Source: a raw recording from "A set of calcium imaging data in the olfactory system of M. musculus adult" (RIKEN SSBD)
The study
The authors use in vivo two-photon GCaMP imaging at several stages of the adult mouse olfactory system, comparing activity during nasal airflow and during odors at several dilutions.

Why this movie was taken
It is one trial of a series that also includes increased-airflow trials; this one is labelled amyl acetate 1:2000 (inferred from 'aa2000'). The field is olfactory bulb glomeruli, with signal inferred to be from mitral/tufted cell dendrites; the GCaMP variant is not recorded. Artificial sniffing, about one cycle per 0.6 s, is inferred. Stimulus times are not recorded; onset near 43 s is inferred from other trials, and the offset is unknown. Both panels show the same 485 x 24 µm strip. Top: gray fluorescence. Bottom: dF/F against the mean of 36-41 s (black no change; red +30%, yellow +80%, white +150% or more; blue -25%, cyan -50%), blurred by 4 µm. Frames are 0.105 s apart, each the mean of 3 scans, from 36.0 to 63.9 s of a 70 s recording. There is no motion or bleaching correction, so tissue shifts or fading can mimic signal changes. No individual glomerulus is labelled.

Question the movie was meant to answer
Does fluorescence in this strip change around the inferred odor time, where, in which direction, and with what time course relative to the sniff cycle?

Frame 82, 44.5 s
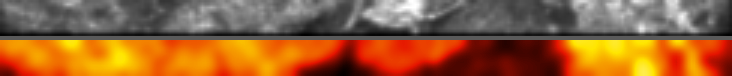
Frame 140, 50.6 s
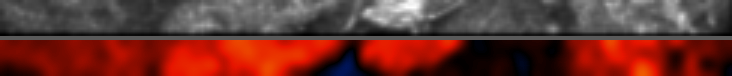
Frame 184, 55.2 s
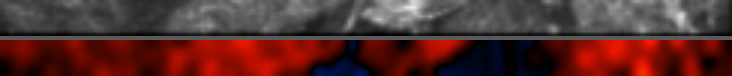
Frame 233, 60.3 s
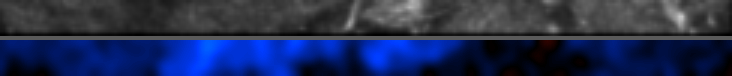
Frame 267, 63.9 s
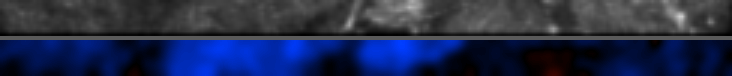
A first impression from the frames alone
Lasting post-odor calcium loss follows the airflow-coupling map rather than the odor-response map. Seen: from 55.2 s the patch and mid-strip fall 20-30% below their pre-odor mean. They stay about 18-24% below for over 8 s, with sharp edges at the mid-strip/far-end border and the patch's outer edge. The same territory stands out at the pre-odor sniff peak at 36.4 s and low at 39.1 s. The opposite end had the largest odor response but settles only about 5% low. The sniff rhythm nearly disappears (<2 points), then recovers to about half, while the resting level hardly moves after 60 s. Inference: airflow-driven input may hold up resting calcium in these glomeruli, and strong stimulation may leave their sensory neurons or terminals depressed. The rhythm recovering before the resting level suggests two processes. A smaller drop follows the airflow companion trial, so odor need not be the cause. A focus shift is the main alternative.

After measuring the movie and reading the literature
Post-odor dimming mostly follows the airflow map
In one strip of one mouse's olfactory bulb, the three areas that had been pulsing with each artificial sniff stayed dimmer than before for at least 8 seconds after an odor response ended, while a neighbouring area that answered the odor at least as strongly but had barely been pulsing dimmed only a little.

What could not be tested comes first: no flow record, no-stimulus trial, second field, terminal imaging or late recovery is supplied, so cause and site are inference. The evidence is 2 of 2 movies of one field, with three pulsing and two non-pulsing territories.

Before the odor, artificial sniffing makes part of the strip pulse every 0.60 s: strongly in the mid-strip and bright patch (about 9 points), moderately at the left end (4.6), hardly in the weak neuropil and right end (about 1). Amyl acetate then drives left, mid and right by +89, +91 and +106%, and the patch by +59%.

When the response ends near 55.1 s, fluorescence falls below its starting level within about a second. Mid and patch lose 26-30%, left 15%, right 7%, weak neuropil 2% (17); the colour panel gives 20-21, 10, 6 and 2% (36). Pixelwise, the drop correlates with pre-odor pulse amplitude at -0.94 and with odor peak at -0.43 (8). The decoded colour panel agrees (-0.95, -0.45), also on the pulsing side alone (-0.91, -0.42), and the pulse map of the airflow trial predicts the odor-trial drop there at -0.88 (36). A shallower version of the same map follows the airflow trial (17), so odor is not required.

The match is not complete. Odor peak keeps a partial correlation of -0.53; inside the left and right ends it is the better predictor; and the right end loses 6-7% after odor with almost no pulse to lose (17, 36). Airflow-trial peaks also correlate with the drop there (8, 36).

Lateral movement is under about 0.3 um, the weak neuropil does not fade, and display scaling does not create the map (8, 17, 36). Blur makes pixels dependent, so the effective sample is the handful of territories.

The best reading is loss of standing, airflow-supported excitation. Airflow sustains mitral-cell activity in rats (31); post-odor habituation of M/T glomeruli has been traced to the periphery (11); M/T suppression often accompanies falling glutamate (24). Part of the match is unsurprising: a territory without standing activity has nothing to lose. Adaptation and a lower nasal flow after the trial remain hard to separate. The left rhythm stays largely intact after airflow (3.0-3.5 points) but falls to 1.1 after odor, favouring adaptation (36). Inhibition inside the bulb is possible (22), and sustained firing of heterozygous receptor neurons in slices is mild counter-evidence (28).

The idea of two recovery processes rests on modest gaps and is not kept (32).

The probable source, Iwata et al. 2017, could not be opened; Fig. 4E-G and S3H may plot these trials. Nearest opened paper is PMC4585128; what is left as new is the resting-level drop ordered mainly by sniff coupling.

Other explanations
1. Lower nasal airflow after the trial than before it, about 25%. For: both trials end near the same time with the same map; airflow off silenced most air-sensitive mitral cells in rats (PMC3027679, 31). Against: left rhythm is largely kept after airflow and mostly lost after odor; unequal drops (17, 36). A trial-specific flow difference cannot be excluded.
2. Inhibition inside the bulb or afterhyperpolarization of mitral/tufted dendrites, about 20%. For: off-suppression and polarity changes in output glomeruli, attributed to the bulb (PMC8474650, 22). Against: the strongly excited right end drops only 6-7%; but it may have little activity to lose.
3. Bleaching, pH or blood volume, about 4% as the main cause. Against: no scaling with odor peak across territories, flat weak neuropil. For a small additive part: within left and right, and in the partial correlation, the drop does follow odor peak (17).
4. Focus shift, about 3%. Against: sub-0.3 um lateral shifts, stable weak/right structures, sharp borders, repeated map (8, 17). No structural channel exists to exclude it fully.
5. Display or baseline normalization, about 3%. Against: amplitude from the other trial predicts the drop, un-normalized values correlate at -0.955 (12), colour panel agrees (36).

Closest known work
Nearest: PMC4585128 (opened passages, 11): GCaMP2 M/T glomeruli; after 30 s odor, responses fall to about 70% at 1 min and recover by 6 min, nerve stimulation unaffected, hence peripheral. Same: output reduced after odor. Left as new: resting level itself falls, ordered by sniff coupling rather than mainly by odor response.
PMC3027679 (opened, 31): rat mitral cells; airflow supports spontaneous and respiration-locked output. Differs: no post-stimulus undershoot or map.
PMC8474650 (opened, 18, 22): output adapts more than input; off-suppression in some glomeruli; attributed to the bulb. Not mapped to sniff coupling.
PMC8059884 (opened, 24): M/T suppression usually with glutamate below baseline, possibly OSN adaptation; during odor.
PMC7198493 (opened, 23, 28): odor and mechanical stimuli share cAMP; OMP-null neurons fall silent, heterozygotes sustain firing; slices.
PMC7378796 (opened, 15): baseline sniff-locking; no post-odor level in passages read.
PMC6597857 (opened, 29): detecting GCaMP suppression depends on baseline activity.
PMC6397952, PMC5719977, PMC3610170, PMC11908152 (passages only, 16, 26, 30, 25): no such map found.
PMC4299258, PMC3098702: not openable (33, 34).

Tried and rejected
Focus shift, drift, bleaching, saturation, shared denominator and display scaling were tested as far as the data allow and judged insufficient (8, 12, 17, 36). Averaging and excerpting: 3-scan means at 0.105 s give about six frames per 0.60 s cycle, so the rhythm is resolved but its amplitude may be slightly smoothed; 4 um blur inflates pixel counts, so pixel correlations are not independent samples; the excerpt ends at 63.9 s, so recovery is unseen; the 36-41 s baseline sets the sign of 'below', but pre-odor drift was under 1 %/s. None would create the territory borders.
'Two processes' (rhythm before level): at 61.4-63.8 s remaining rhythm loss vs level drop is 0.71 vs 0.88 mid, 0.66 vs 0.81 patch, 0.62 vs 0.86 left; in the airflow trial mid shows no gap (0.78 vs 0.76), patch 0.71 vs 0.86 (32). Gaps are modest and a nonlinear indicator is not excluded; not kept.
Strict independence from odor drive: rejected (partial r -0.53, right end -7%, within left and right) (17). Sniff phase shifts not interpreted (17).

